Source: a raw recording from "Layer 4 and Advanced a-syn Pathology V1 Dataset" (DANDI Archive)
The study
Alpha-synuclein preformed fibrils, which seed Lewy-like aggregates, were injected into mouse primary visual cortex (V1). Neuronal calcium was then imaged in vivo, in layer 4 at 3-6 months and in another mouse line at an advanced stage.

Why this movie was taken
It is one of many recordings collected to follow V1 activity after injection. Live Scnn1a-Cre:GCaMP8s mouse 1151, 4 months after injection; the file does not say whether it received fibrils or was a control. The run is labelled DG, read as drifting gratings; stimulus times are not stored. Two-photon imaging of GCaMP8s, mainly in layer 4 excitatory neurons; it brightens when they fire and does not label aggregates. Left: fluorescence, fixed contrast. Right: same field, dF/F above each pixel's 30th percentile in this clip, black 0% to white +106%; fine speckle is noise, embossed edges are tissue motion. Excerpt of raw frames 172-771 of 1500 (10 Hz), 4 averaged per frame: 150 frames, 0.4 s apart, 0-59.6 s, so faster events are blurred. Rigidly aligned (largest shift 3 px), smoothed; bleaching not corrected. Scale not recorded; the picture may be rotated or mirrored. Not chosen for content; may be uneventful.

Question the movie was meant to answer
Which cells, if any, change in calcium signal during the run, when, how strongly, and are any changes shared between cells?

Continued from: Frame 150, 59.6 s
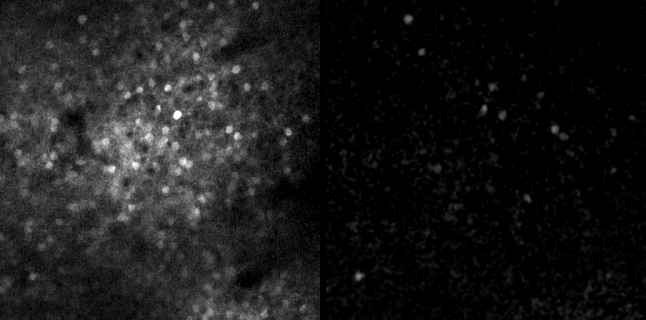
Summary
Layer 4 excitatory neurons receive thalamic visual input and relay it within cortex. Spiking lets calcium in and brightens GCaMP8s, then pumps clear the calcium. Here the network stayed sparse, with small groups active in overlapping succession among many quiet cells.

About six scattered neurons were active at 0.0 s and faded over 2-3 s. One neuron near the center dominated at 5.6-6.8 s. From 9.6 s a lower-left pair and an upper-left cell stayed active for several seconds. From about 19 s activity passed to a far-left cell and two members of the opening group, and from 29 s a larger group built up. It was still strong at 32.8 s, then wound down by 36.0 s. The central neuron and its upper-left partner were active, with dips, from about 42 s; the partner faded from 54.8 s while the central neuron stayed strong to 56.0 s. Brief relays followed, leaving only weak signals at 59.6 s.

A mesh-like rise came and went throughout. Tissue brightened by about a quarter between the dimmest and brightest frames, the larger dark vessel by only 6%, and quiet somata kept their contrast. This fits neuropil activity, which is coherent over at least 200 µm in mouse V1 [PMC5519560], better than focus shifts, although small ones cannot be excluded.

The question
The movie answers this partly. It shows clearly that many scattered neurons change, often from near baseline to the +106% ceiling, so the largest peaks cannot be measured. Roughly 80 cell-sized spots rose clearly above their surroundings at some point, but never more than about 15 at once. Some responses lasted under a second, others many seconds. Sharing was partial: separated cells were active together at 0.0, 32.8 and 52.0 s, while others stayed quiet, and no frame shows a field-wide burst of somata. Motion blur makes weak signals uncertain in a few frames, such as 15.6 and 34.0 s.

A cell active for most of the clip would have a raised baseline and look falsely quiet. Without stimulus times, treatment or a matched control mouse, neither tuning nor a synuclein effect can be judged.

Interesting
1. The central neuron, its upper-left partner and the upper-edge cell are active together at 0.0 s and again at 52.0 s. The central neuron's trace correlates with its partner's (r = 0.90) and with the upper-edge cell's (r = 0.65) more than with any time-shifted copy; partner and upper-edge cell are less certain (r = 0.64, matched by 7% of shifts). They could be a recurring ensemble with shared input or tuning. Confidence is moderate for the pair and low for the trio, because one minute holds few events and the central cell was active at 32.8 s without the other two. Test: repeat across many gratings and in darkness.

2. Adjacent cells can peak apart, as the right-hand pair did, near 51 and 54 s. Over the whole clip the two are still positively correlated (r = 0.42), so they share some drive. This fits the intermingled tuning known in mouse V1 [PMC5519560]. I am fairly sure of the timing difference, but not of its cause. Test: measure each cell's orientation tuning after neuropil subtraction.

3. Some cells stay active for many seconds: the lower-left pair from about 9 s to beyond 16 s, the central pair from about 42 s. GCaMP8s falls by half in about 0.2 s in mouse brain [PMC10060165], so the sensor alone does not explain this. Sustained drive, raised excitability or slow calcium clearance could. Test: record spikes alongside calcium, and compare fibril-injected with control mice, matching cells to aggregates by later staining.

